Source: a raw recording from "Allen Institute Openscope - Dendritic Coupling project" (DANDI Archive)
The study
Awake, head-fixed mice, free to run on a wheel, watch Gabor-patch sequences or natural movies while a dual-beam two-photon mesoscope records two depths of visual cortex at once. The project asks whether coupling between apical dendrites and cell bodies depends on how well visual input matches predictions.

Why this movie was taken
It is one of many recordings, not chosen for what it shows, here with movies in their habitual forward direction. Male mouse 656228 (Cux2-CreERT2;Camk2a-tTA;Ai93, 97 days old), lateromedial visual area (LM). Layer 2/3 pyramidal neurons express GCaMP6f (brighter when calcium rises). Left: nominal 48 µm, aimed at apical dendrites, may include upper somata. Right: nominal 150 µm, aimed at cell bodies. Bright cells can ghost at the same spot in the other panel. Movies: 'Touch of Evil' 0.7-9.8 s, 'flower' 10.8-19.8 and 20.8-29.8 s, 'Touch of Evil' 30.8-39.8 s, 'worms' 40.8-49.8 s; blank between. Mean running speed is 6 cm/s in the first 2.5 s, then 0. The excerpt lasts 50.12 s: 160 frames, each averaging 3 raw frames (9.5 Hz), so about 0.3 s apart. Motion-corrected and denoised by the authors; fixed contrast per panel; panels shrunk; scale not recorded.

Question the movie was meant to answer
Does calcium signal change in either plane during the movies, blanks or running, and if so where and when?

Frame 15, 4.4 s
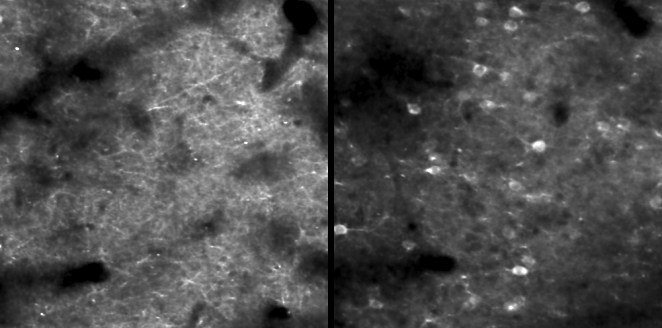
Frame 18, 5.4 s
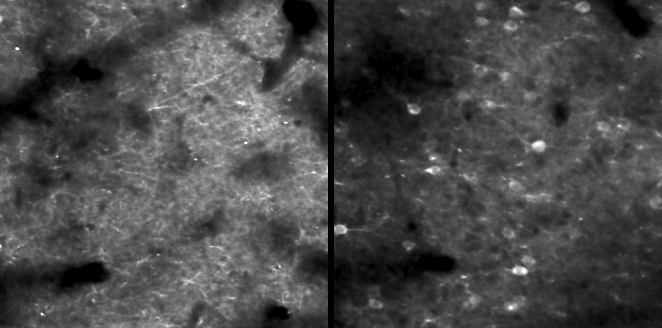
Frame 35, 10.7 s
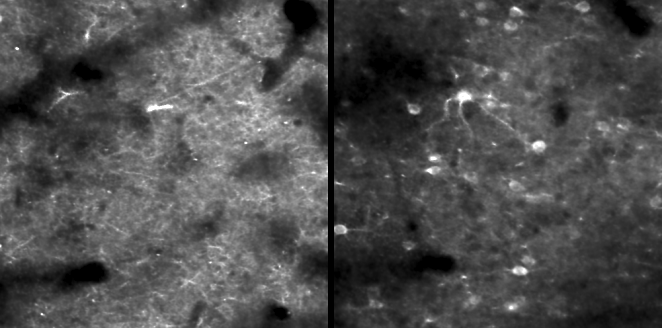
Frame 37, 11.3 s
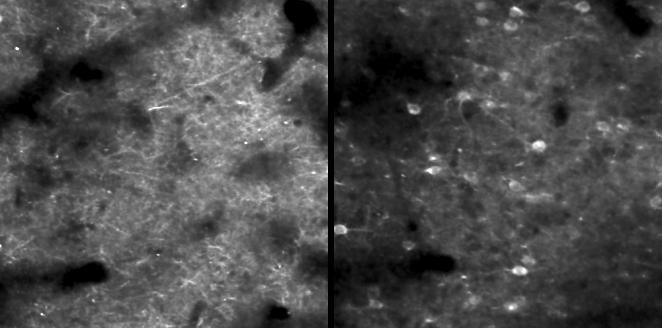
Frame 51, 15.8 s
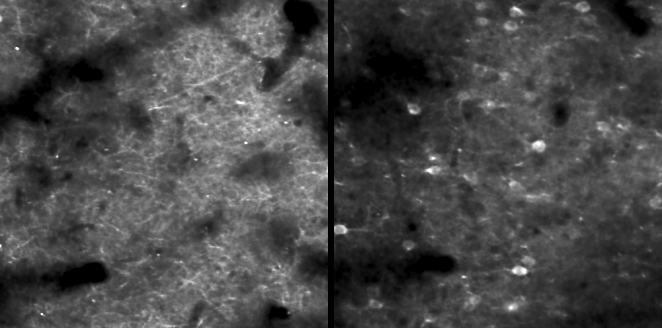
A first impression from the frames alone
One ordered multi-cell sequence plays in three clips, including one listed under another title. Seen: the same structures fire in the same order in the clips starting at 0.7, 20.8 and 30.8 s, about 2.6-5.7 s after onset, with each step agreeing within about 0.3 s. The first flower clip and worms show no such sequence. Established knowledge: repeated natural movies can evoke responses of fixed timing and variable size. Inference: agreement across several cells makes chance unlikely, but the title mismatch leaves three options: a wrong label, shared visual features, or an internally timed sequence launched after only some onsets. The last would be the most unusual.

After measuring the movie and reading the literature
A repeating cell sequence exposes doubtful movie labels
The same visual-cortex cells light up in the same order in three of five movie clips and again in one of five clips two days earlier, most simply because the mouse saw the same film each time and some film titles attached to the clips are wrong, although the films actually shown could not be checked.

Which films were on the screen could not be checked: no displayed frames, photodiode or stimulus table were available. What follows separates the seen sequence from the inferred title error.

Seen: in 3 of 5 clips a few layer 2/3 cells and processes in LM fire in a fixed order. A short deep process, a hazy soma and shallow segments come at about 2.5-2.8 s, an upper soma and a lower ring soma near 4 s (the latter again near 5.5 s), and an upper process at 5.0 s. Timing agrees within one 0.3 s frame while sizes vary. A search not favouring these clips found 10 of 116 spots for this triple and 0-1 for the other nine. With clip edges excluded, the three pairs share 11-16 of 130 spots, against 0-2 elsewhere and a null maximum of 5. Several spots may share a cell.

The same field two days earlier matches the template in 1 of 5 clips, the one titled flower, 0.3-0.5 s early and with altered sizes; on the Gabor day it is absent as a sequence. This cross-day match holds for the spot template (cell-shuffle p=0.004 with 11 spots) but not for five deep spots (p=0.071), and the whole-panel correlation is only borderline.

Do responses follow titles elsewhere? In 15985252 they do, in three flower pairs (7-10 of 69 spots). In 15984676 they partly do not: differently titled pairs 1-4 and 2-5 share 16 and 14 of 216 spots, and same-title pair 2-4 shares 0; but same-title pair 3-5 shares 12. In the day-95 file the conflict (2-4) appears in whole panels only, 3 of 160 spots. So the conflict is clear in 2 of 4 natural-movie files, weak in one, absent in one.

The simplest account, at 80%, is that clips 1, 3 and 4 were one film and a title is wrong, in the source tables, time alignment or captions. This is inferred. A one-clip shift nearly suits the main file but not the others. One observation leans the other way: a separate group of shallow segments fires near the end of both clips titled flower (19.4 and 29.4 s). Shared features between two films (7%) and an internally launched sequence (6%, no full-session test) remain open. Frame averaging, denoising and excerpting would not make the repeats, though time alignment could make the mismatch.

The nearest opened paper, PMC8397750, already reports precisely timed, gain-variable movie responses across weeks in V1. What is left here is a small LM example and a warning, for these files, to check stimulus tables before comparing titles.

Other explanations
1. Internally timed sequence launched after some onsets only (about 6%). For: the titles as given; absence from clip 2, also titled flower. Against: in 15984676 two different response sets each repeat across titles (16 and 14 spots), and a same-title pair has 0; no ordered recurrence on the Gabor day. Not run: full-session search including long grey periods.
2. Two films sharing features, titles correct (about 7%). For: needs no error. Against: several spots would have to follow both films to within 0.3 s and yet fail in a clip titled flower (0.03), and in both Touch of Evil clips on day 95 (0.05, 0.17). Responses to a same film can fail or fade, so this is not excluded.
3. Every title displaced by one clip (sub-case of the best explanation). Fits flower on clips 3 and 4; needs an unseen flower title before clip 1. Against: it predicts 2=5, seen in only 2 of 130 spots, though Touch of Evil also repeats weakly elsewhere. No single shift explains all files; cause unknown.
4. Running, arousal or eye movements (about 5%). Running is 0 after 2.5 s; pupil and gaze unavailable.
5. Chance (under 1%): 10 spots against 0-1 in the other triples; 11-16 against a null maximum of 5.
6. Processing artefact (about 1%). Averaging of three frames sets the 0.3 s precision, and denoising could smear or share signal between nearby pixels, but neither would create the same ordered events at the same latency in three clips 10-30 s apart. No duplicated frames (minimum difference 1.19). Excerpting or time alignment cannot create the sequence, but could create the title mismatch; untested.

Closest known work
Nearest, opened (passages): PMC8397750. Repeated natural movie in mouse V1 L2/3 gives sparse episodes, precise in time over weeks, unstable in gain. Same: fixed timing, variable size, survival across days. Differs: V1, GCaMP6s, one movie, many repeats. Left as new: only a case in LM and the title conflict, which is a data-quality matter.
PMC8397766 (opened, passages): 30 s Touch of Evil clip in V1; responses drift across sessions with gain and loss of peaks. Same: repeatable responses that partly change. Differs: V1, one film.
PMC8376248 (opened, passages): L2/3 ensembles and temporal sequences persist across days in spontaneous and evoked activity. Relevant to the internal reading. Differs: gratings, about 1 s windows.
PMC10619982 (abstract only): movie-segment-selective firing across the visuo-hippocampal network.
PMC10860604 (opened, passages): somata and apical dendrites, pattern violations; no natural movies found.

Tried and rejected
- My first draft said 3 of 4 files conflict with titles and that matches fit three or fewer films. The stricter test weakened this: 15984916 conflicts only in whole panels, and 15984676 pairs 3-5 (12 spots, same title) and 2-3 (6 spots) also exceed the null, so its clean split into pairs was wrong. Both claims are dropped.
- Film identity from background light: no consistent blank/movie step, no positive control, uninformative.
- Naming clips 2 and 5 by cross-day similarity: at most 0.114, below null p99 of 0.131 in the right panel; left panel 0.101-0.104 for two pairs, above p99 0.077 but matching worms, not Touch of Evil, and below the maximum 0.126. No answer.
- One common title shift for all files: none found (inference).
- Other shared groups at 19.4 and 29.4 s (bright at 0.0 s) and at 38.8 and 48.9 s. The first is shared by clips 2 and 3, both titled flower, so it could favour those titles; the second crosses titles (Touch of Evil, worms). Both lie near clip ends and are unexplained.
- A check failed and was redone as a check. Checks print times with 0.31325 s per frame; the error is at most 0.3 s.

